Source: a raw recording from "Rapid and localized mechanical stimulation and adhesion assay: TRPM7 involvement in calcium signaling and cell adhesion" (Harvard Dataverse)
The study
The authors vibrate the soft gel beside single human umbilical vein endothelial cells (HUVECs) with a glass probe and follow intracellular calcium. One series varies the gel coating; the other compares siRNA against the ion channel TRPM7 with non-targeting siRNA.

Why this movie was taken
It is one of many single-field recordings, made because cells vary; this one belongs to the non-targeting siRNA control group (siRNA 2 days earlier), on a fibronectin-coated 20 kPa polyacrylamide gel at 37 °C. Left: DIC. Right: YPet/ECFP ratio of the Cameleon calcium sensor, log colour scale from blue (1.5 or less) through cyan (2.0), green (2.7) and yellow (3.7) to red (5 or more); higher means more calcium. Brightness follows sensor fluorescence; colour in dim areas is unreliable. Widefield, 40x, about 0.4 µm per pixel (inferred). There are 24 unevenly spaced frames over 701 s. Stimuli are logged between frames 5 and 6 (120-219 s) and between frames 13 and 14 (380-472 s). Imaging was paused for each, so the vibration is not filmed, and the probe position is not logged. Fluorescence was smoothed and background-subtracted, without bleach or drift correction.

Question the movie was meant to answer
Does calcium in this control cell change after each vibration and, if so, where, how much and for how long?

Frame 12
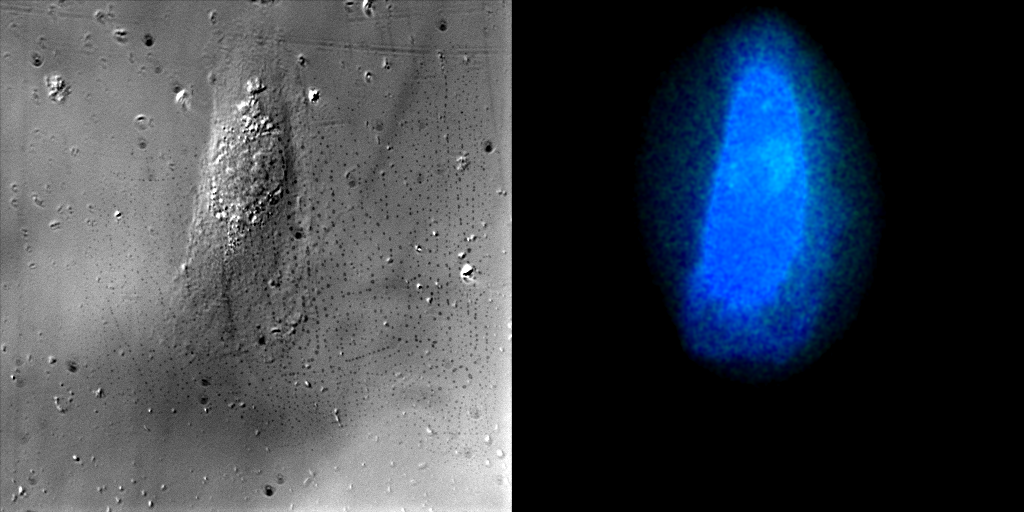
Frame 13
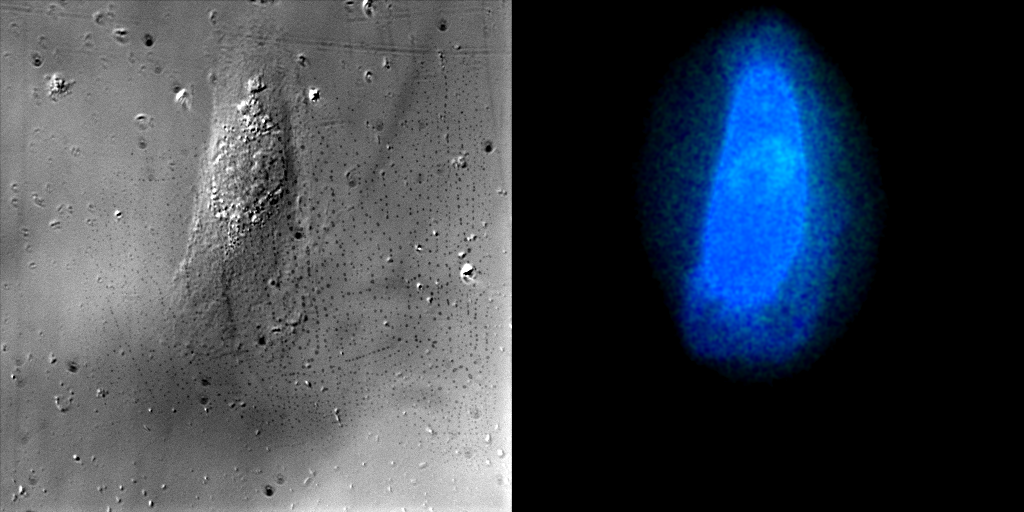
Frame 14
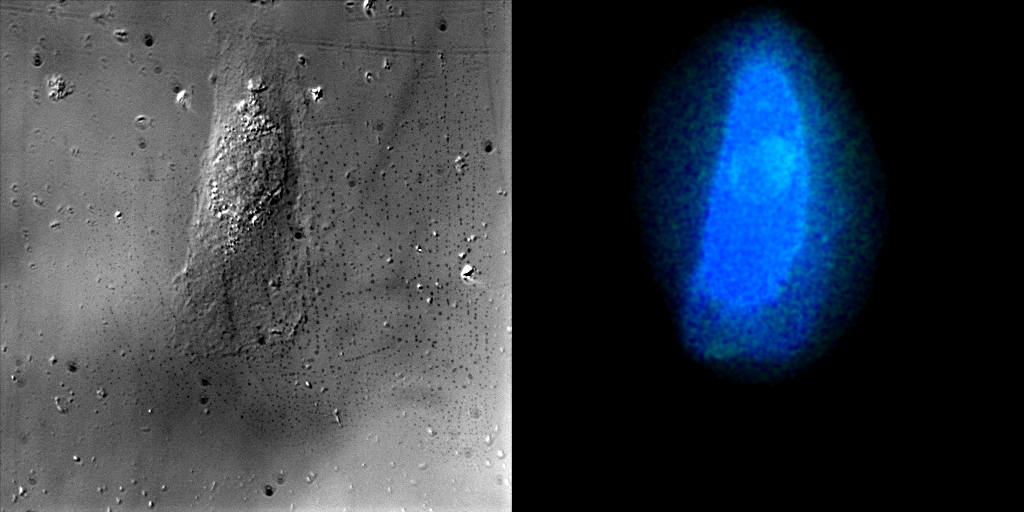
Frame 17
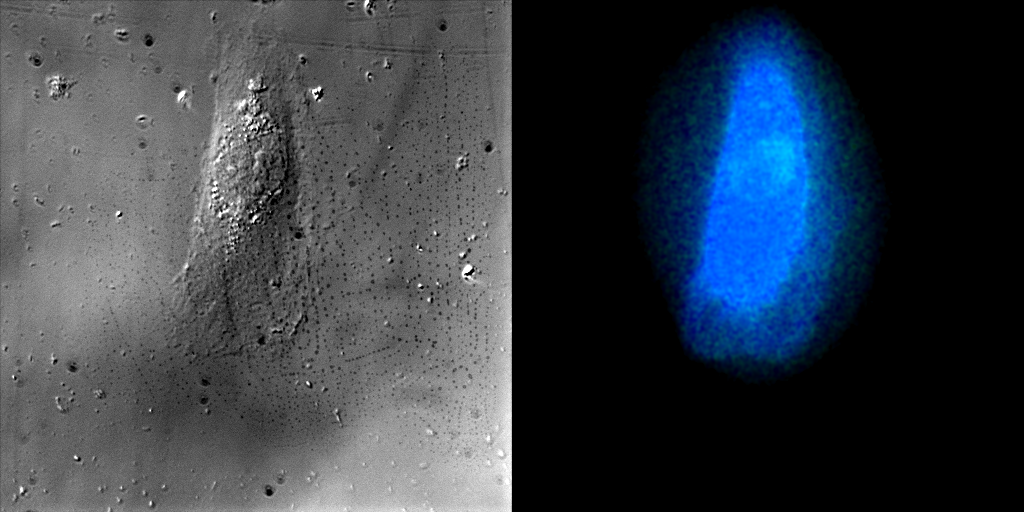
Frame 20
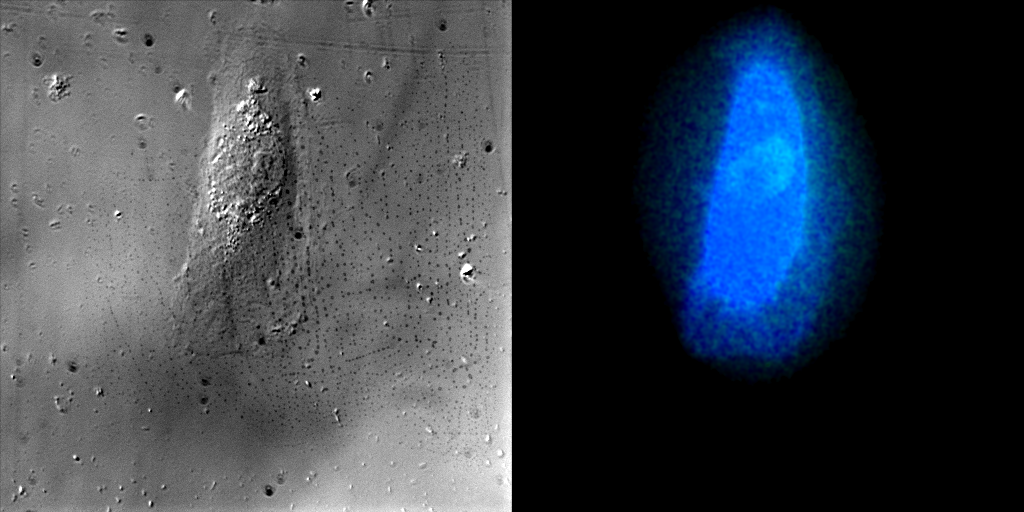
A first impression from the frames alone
Small calcium rise confined to one stretch of lamella margin after the second vibration. Seen: the Cameleon ratio in a margin patch about 15 µm across is about 1.77 in frames 14 and 15, 1.74 in frames 16 and 17, and 1.64-1.65 in earlier and later frames. The nucleus, body and tapering end do not follow. Established: HUVEC responses to substrate vibration are usually whole-cell, with local ones a minority. Inference: calcium entered near the loaded adhesions without recruiting IP3-driven ER release. A response this small and local would be lost in a whole-cell average, so control cells scored as non-responders may include cells like this one.

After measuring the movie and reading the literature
Small local calcium rise after second gel vibration
After the second of two shakes of the gel beside it, this one cell shows a brief, roughly 5-10% rise in calcium signal along one stretch of its edge, a weak version of the near-probe response that the source paper describes as typical.

The raw-channel test was not possible, so this rests on decoded ratios from one event: 1 cell, responding to 1 of 2 vibrations. Within that limit the rise is real. At the lower-left lamella margin the Cameleon ratio stays between 1.636 and 1.676 through frame 13, is 1.766, 1.780, 1.741 and 1.731 in frames 14-17, and returns to 1.656 in frame 18. The nucleus does not follow. None of 84 equally bright discs elsewhere changes by more than a quarter as much.

The patch lies on a steep, dim edge, where ratio imaging misleads. Registration leaves the values unchanged. Removing the misalignment and background error fitted to distant parts of the cell leaves +9.1, +6.7, +4.9 and +2.7% at the margin in frames 14-17, against at most +2.0% in the other 20 frames. Frame 17 is thus marginal, and the neighbouring bottom edge also drifts up slightly, as it does in frame 9 without a fresh stimulus. The signal spreads inward to about 50 pixels in frame 15; a wider spread is not distinguishable from noise.

No projection or excerpting of a stack is involved: these are single widefield planes. Smoothing, per-frame background subtraction and 8-bit colour coding could produce small edge errors, but not ones confined to this stretch at this size by the tests above. The imaging pause hides the vibration and could hide an earlier peak, or a fast response to the first vibration.

Particles on the gel below this margin vanish during both pauses, which fits a probe there; its position is inferred. Local geometry is ordinary: in 5 of 5 other movies the first post-vibration rise is local, with 23 to 124% at the peak; the peak is at the margin in 3, and one TRPM7 cell does not stay local.

The nearest paper is the source itself, PMC4422584: most cells show a transient near the probe, weaker farther away. The usual whole-cell response quoted by the reader belongs to the 2011 device (80% global, 20% local). Nor would such cells be lost in a whole-cell average, since the paper measured a 50-pixel disc near the probe; that disc gives about 5.4% here.

Entry at loaded adhesions without store release is plausible from the 2011 drug experiments but untested here. What remains new is one null-then-positive pair of stimuli, which probe contact could explain. The finding is real, small and already described as a kind.

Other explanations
Motion, focus or channel-misalignment artefact at a steep edge (about 5%). For: the patch is on a dim, steep edge; the DIC edge rearranges slightly between frames 13 and 14; fitted misalignment explains part of frames 16-17 (residuals fall from 0.050 and 0.047 to 0.040 and 0.028); raw channels are unavailable. Against: frames 14-15 need about 1.7 px, fitted shifts are 0.36 px or less, and other equally steep edges average -0.003 to +0.006.
Background-subtraction error (about 2%). Against: other dim margins and the halo do not share the rise.
Spontaneous transient coinciding with the vibration (about 3-5%). Against: no similar event in the other 20 frames. For: only one event, and sparse sampling would miss brief ones.
Brief local membrane leak: cannot be separated from channel opening; the ratio recovers by frame 18.
Why the first vibration gave no rise (probe contact, sensitisation, or a transient over before imaging resumed): cannot tell.

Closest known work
PMC4422584 (opened): nearest. Same dataset and same local near-probe transient. What differs: this response is small and follows the second, not the first, vibration. Nothing else is left as new.
PMC3203865 (opened): same laboratory, HUVEC, Cameleon, gels of about 20 kPa; 80% global and 20% local in controls; local responses dominate with thapsigargin, U73122 or gadolinium; EGTA abolishes most. Differs in probe geometry (13 µm away, 25 µm deep, horizontal vibration) and has the drugs that supply the mechanism inferred here.
PMC8429465 (not opened, search abstract only): TRPM7 microdomain calcium entry by FRET; different stimulus.

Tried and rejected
Local registration, edge-gradient and 1/brightness regression, a same-size disc null and a stricter fit with a 20-frame null: none removes frames 14-16. First-vibration response: none found. YPet/ECFP reconstruction: suggestive only; brightness-on-ratio slopes in other movies were inconsistent (-0.74 to +1.17). My first draft said that all five other movies peak at the margin and that the signal spreads to 70-90 px; a check supports only 3 of 5 for the first and about 50 px for the second. An earlier automatic peak in two movies fell on dim noisy edges and was replaced with a brighter mask. Literature searches gave nothing closer.

